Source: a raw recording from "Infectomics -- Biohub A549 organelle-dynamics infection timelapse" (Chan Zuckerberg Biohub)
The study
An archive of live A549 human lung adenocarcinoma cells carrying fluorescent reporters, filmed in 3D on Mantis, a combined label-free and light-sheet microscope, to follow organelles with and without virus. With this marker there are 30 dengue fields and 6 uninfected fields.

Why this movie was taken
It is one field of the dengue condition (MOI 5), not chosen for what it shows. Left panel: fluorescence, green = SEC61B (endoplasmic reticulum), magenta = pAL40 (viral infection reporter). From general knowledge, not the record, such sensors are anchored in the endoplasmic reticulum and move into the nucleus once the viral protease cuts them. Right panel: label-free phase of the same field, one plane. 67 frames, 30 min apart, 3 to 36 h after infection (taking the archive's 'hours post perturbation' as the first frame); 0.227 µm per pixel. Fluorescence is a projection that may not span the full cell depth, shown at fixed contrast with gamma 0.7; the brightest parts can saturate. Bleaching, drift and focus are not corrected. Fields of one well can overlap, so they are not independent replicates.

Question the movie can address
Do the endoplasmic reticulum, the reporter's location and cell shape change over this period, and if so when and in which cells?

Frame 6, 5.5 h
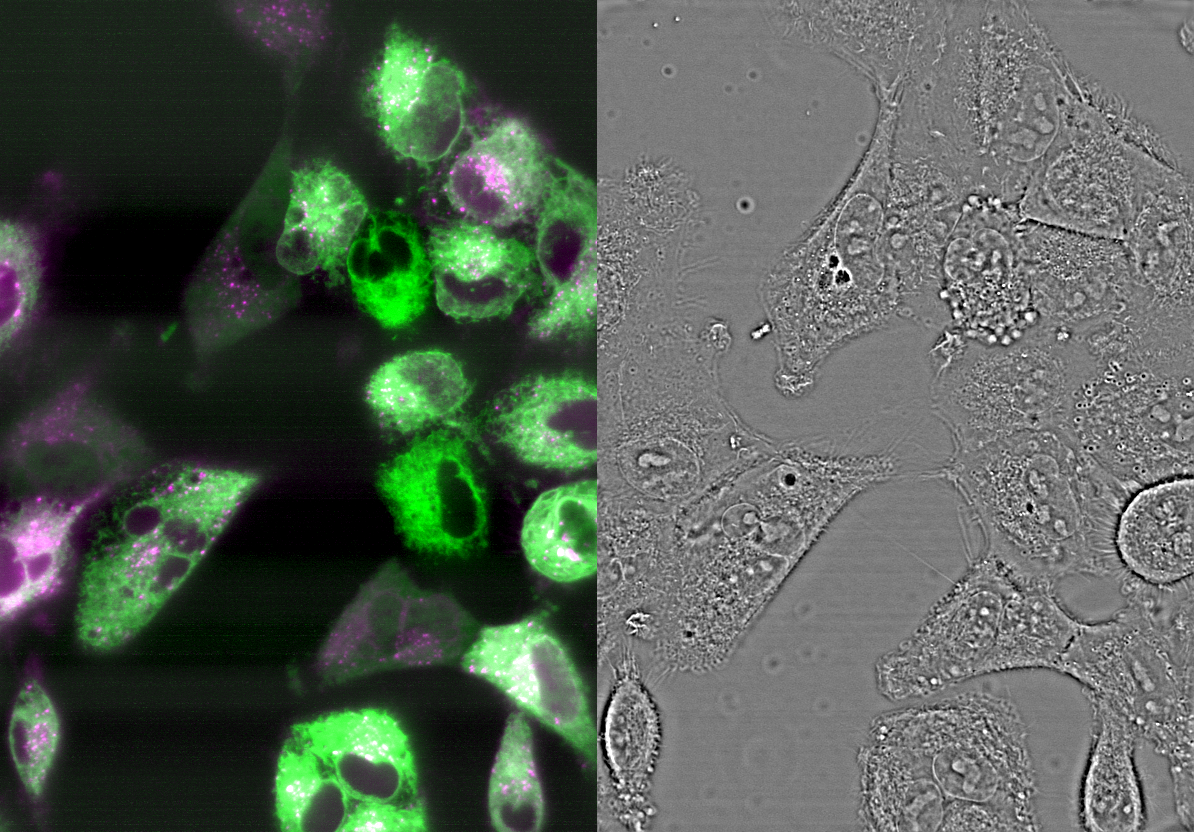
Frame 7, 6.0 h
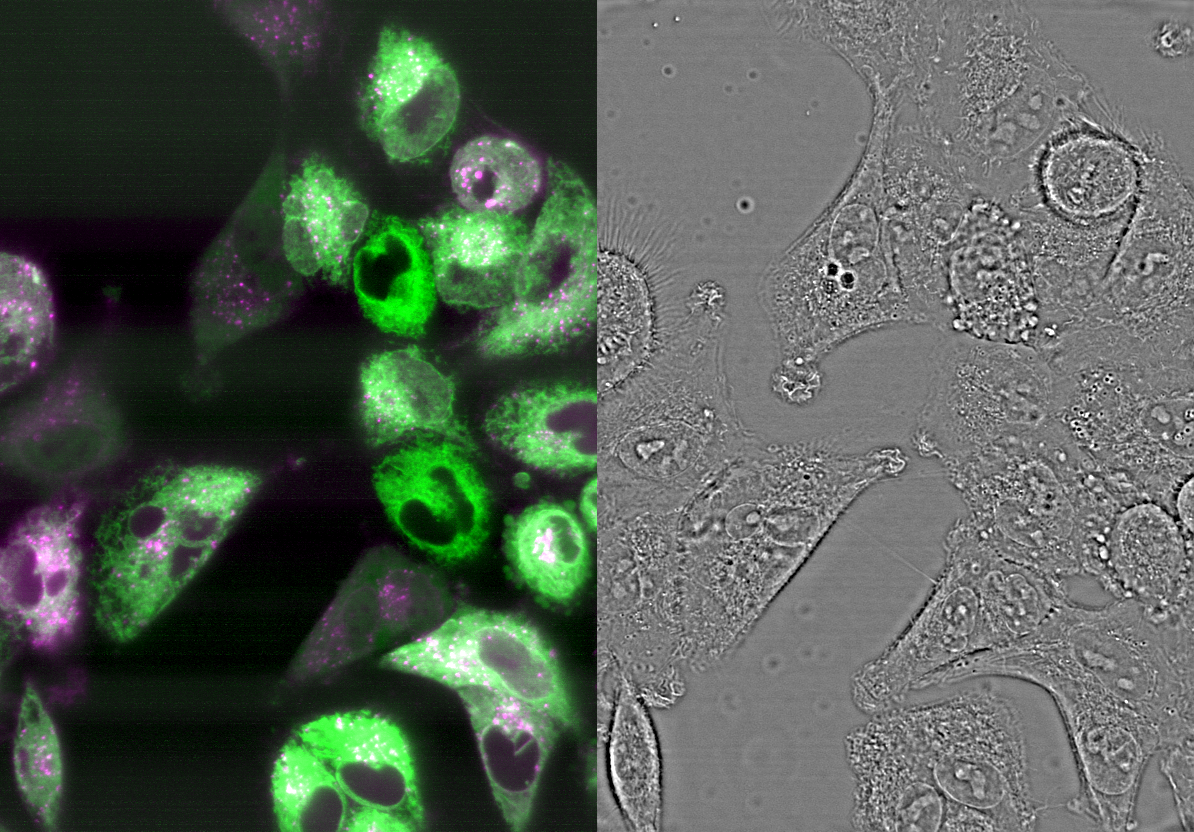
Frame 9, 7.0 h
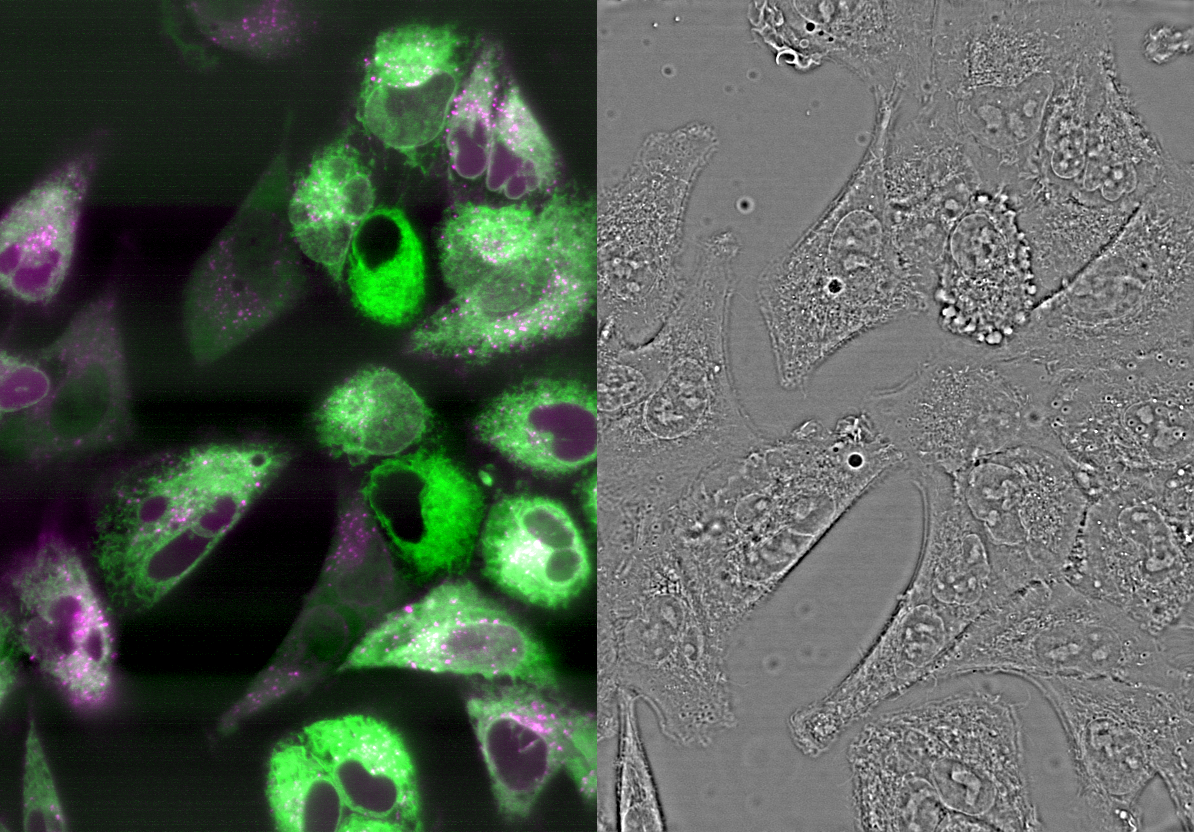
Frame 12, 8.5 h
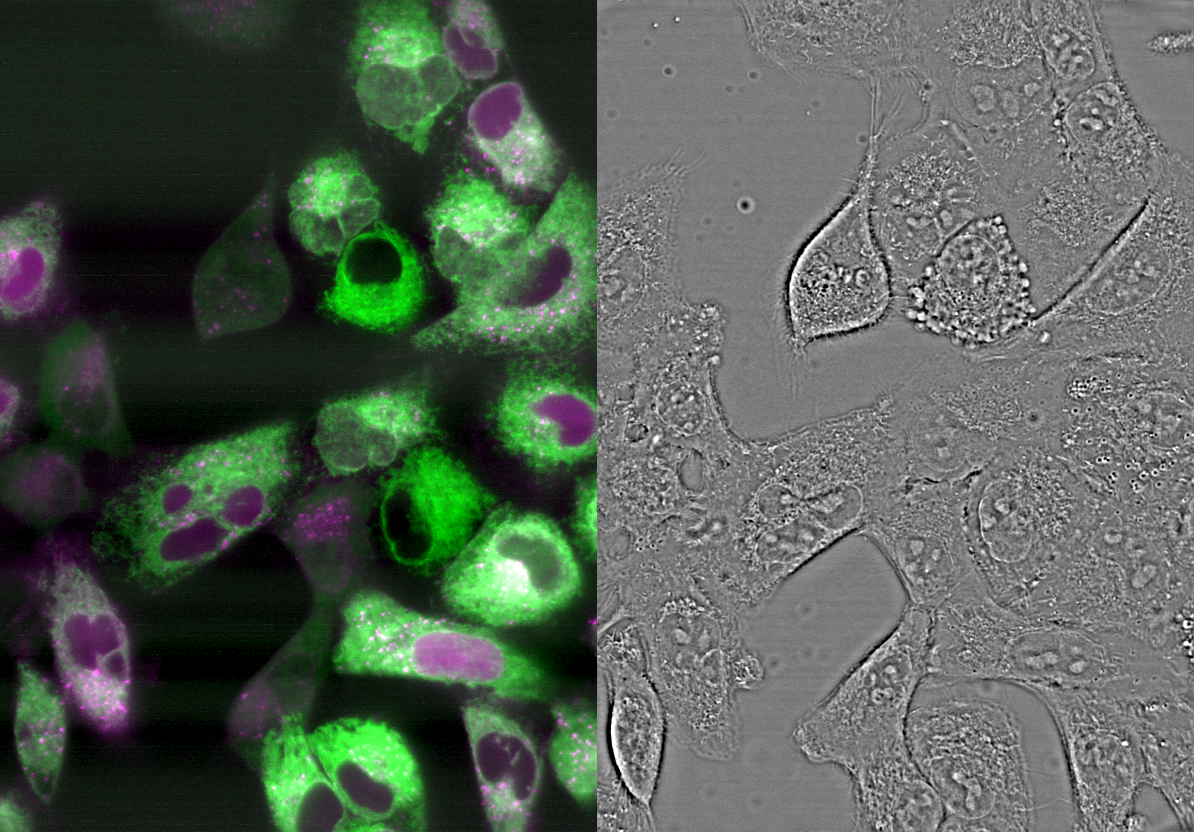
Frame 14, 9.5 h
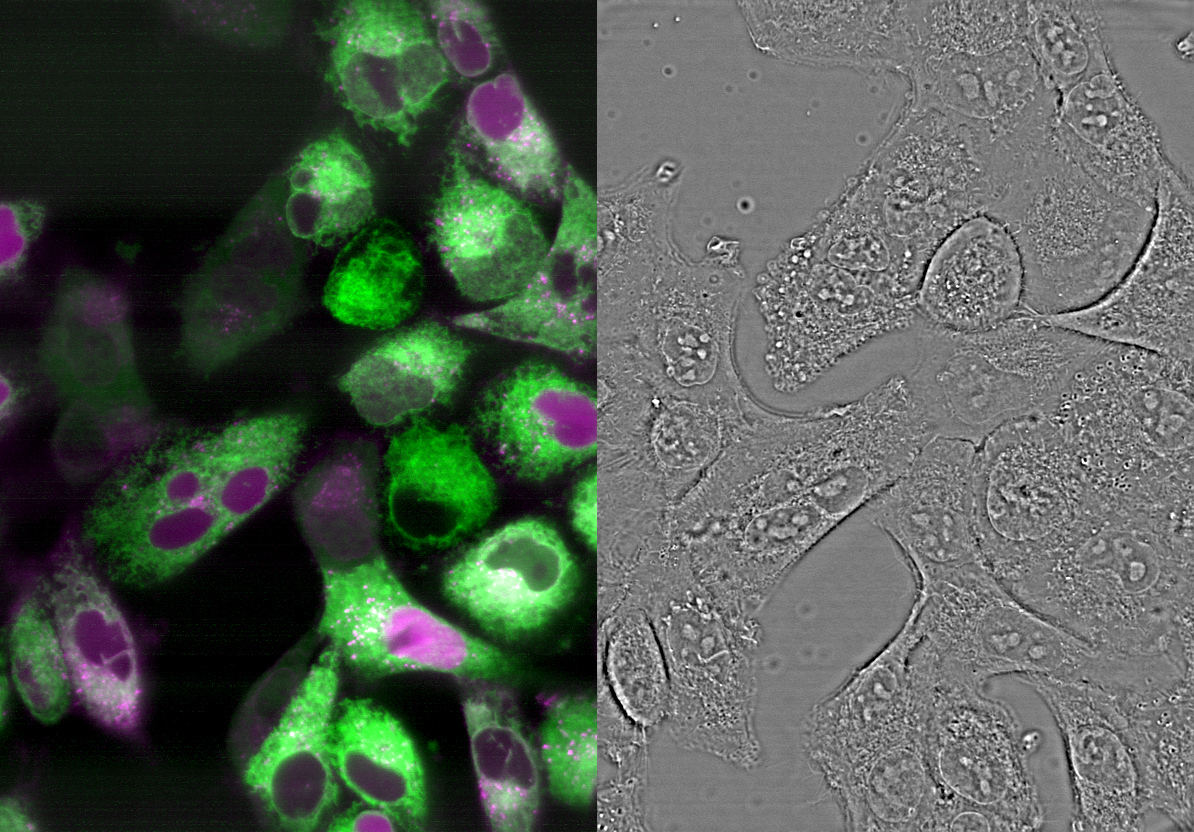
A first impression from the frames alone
A cell keeps uncleaved-looking reporter on its ER through mitosis while nearly all its reporter-positive neighbours fill their nuclei. Seen: pAL40 stays with SEC61B in this cell while neighbouring nuclei fill from 7-12.5 h. The cell is pinching in two at 29 h, and both daughters keep comparatively dark nuclei to 36 h. Envelope breakdown therefore does not by itself load the nucleus, whereas responder daughters refill within about half an hour. Known: a membrane-anchored reporter should segregate with ER, and a freed one should be re-imported. Inference: this cell lacks active viral protease at an MOI where most cells seem exposed, through missed entry, restriction of replication or a non-cleavable reporter. It also divides late and keeps an open ER, so it is the best internal comparison for ER shape.

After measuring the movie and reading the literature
One dengue-exposed cell family never lights its nuclei
In a dengue-exposed dish where most nuclei light up with an infection sensor, one cell stayed dark, as did its likely sister while in view and its two daughters, so division by itself does not trigger the signal; that they lack working viral protease is likely but untested.

What is untested comes first: no viral stain, no cleavage-dead sensor, and no division measured in the labelled uninfected wells. The cause is therefore inference.

Dengue protease is expected to free this sensor from the endoplasmic reticulum so that it enters the nucleus. In this field most nuclei fill; 22 of 24 spots placed on bright nuclei at 22.5 h gave nucleus/ER ratios of 2-14. One reporter-bearing cell does not fill. Its reporter lies on ER and nuclear rim, with a ratio of 0.35-0.48 from 7.5 to 15 h, close to SEC61B in the same masks. It divides at 28.5-29 h, and both daughters stay at 0.20-0.53 to 36 h.

The cell itself was born at 5.5-6 h from a parent rounding at the image edge. A likely sister also stays dark while measured, to 19.5 h. The edge cuts the parent, so kinship is likely, not proven. This is one family.

Mitosis is the useful test. In 2 of 2 responder divisions the freed reporter floods the cytoplasm and is in the nuclei at the first frame after division. In 3 of 3 measured non-responder divisions, one each here, in D3 and in D2, it does not load the daughters. Envelope breakdown alone is thus not sufficient in these cells. D2 is labelled dengue but looks uninfected; true controls remain to be checked.

Some numbers go the other way. In D3 nuclear reporter (0.26-0.52, once 0.71) is above nuclear SEC61B (about 0.1), and D2 shows a smaller excess. Haze cannot explain that. Red background may, but weak cleavage is not excluded there. Responders also divide, so division does not mark a healthy cell.

The images are a projection that may miss part of the cell depth, shown at fixed contrast. Projection adds ER haze over nuclei, which raises the dark ratios; it could not empty one nucleus while neighbours in the same frames are full. Edge cropping does limit the family history.

The simplest account is little or no active protease, about 70%; a faulty sensor in the lineage is the main rival. Missed entry, failed replication and interferon protection cannot be told apart. The pattern fits mock cells and dead-protease controls of the nearest paper I opened, PMC9640912. What is left as new is small: how the cut and uncut sensor behave in mitosis, and one non-responding family. It is a useful internal comparison cell rather than a discovery. Counting sister agreement across all fields, with NS3 or dsRNA staining at the end, would decide whether the state is inherited.

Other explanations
1. Sensor defect in the lineage (lost cleavage site or import signal) in an infected cell: about 17%. For: shared by relatives; some cells show SEC61B without visible reporter, so the line is heterogeneous. Against: spread ER; similar cells in 2 of 2 responding fields, though that also fits a common defect. 2. Weak or very late infection below detection: about 8%. For: D3 nuclear excess. Against in the main cell: nuclear signal falls and tracks SEC61B. 3. Protease active but freed part not imported or quickly lost: about 4%. Against: ER pool persists, no diffuse cytoplasmic signal in mitosis. 4. Display, focus, projection or bleaching artefact: about 1%; neighbours fill in the same frames. 5. Envelope breakdown itself loads nuclei: contradicted in 3 of 3 measured non-responder divisions (main, D3, D2).

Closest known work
Nearest, opened in passages: PMC9640912, FlavER. Same: ER sensor that moves to the nucleus on flavivirus protease cleavage, with an ER marker in the same cell; catalytically dead S135A protease does not move it; live nuclear reporter/ER ratio in mock (n=12) and DENV-infected (n=23, MOI 10) U2OS cells over 20 h; half-maximum about 14 h; ER signal rises only with infection. Differs: U2OS, shorter, and the passages I read show no non-responders inside an infected well and no mitosis. The Figure 7 caption suggests mock cells resemble this one. Left as new: only the behaviour of uncleaved and cleaved sensor through mitosis, and one family of non-responders. Not opened: PMC5850402 (search result), earlier real-time Zika reporter cells; PMC5676043 (abstract), herpes simplex, cell-cycle-linked proteins correlate with infection success; PMC6039982 (abstract), A549 pedigrees under a toxin, no virus; PMC9682998 (abstract), interferon protects A549 bystanders from another virus.

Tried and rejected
Automatic masks doubled in size or failed in many frames from 26 on; fixed spots were used for frames 47-67. Spots at frames 42 (0.37) and 46 (0.93) used centroids of bad masks; 46 missed the nucleus (SEC61B 0.64). Faint top-left cell: looks unfilled but 0.85-0.88 with SEC61B 0.70-0.82, too near background to count. D2 seeds ranged 0.26-1.06; the highest have SEC61B near or above 1 and probably missed nuclei, but 0.73-0.87 spots with SEC61B 0.17-0.55 are not all explained this way; two of those are very dim. Prevalence of non-responders, ER shape and divisions in C2 were not measured. Searches 28 and 34 found nothing on sister-cell flavivirus outcome; titles and abstracts only.

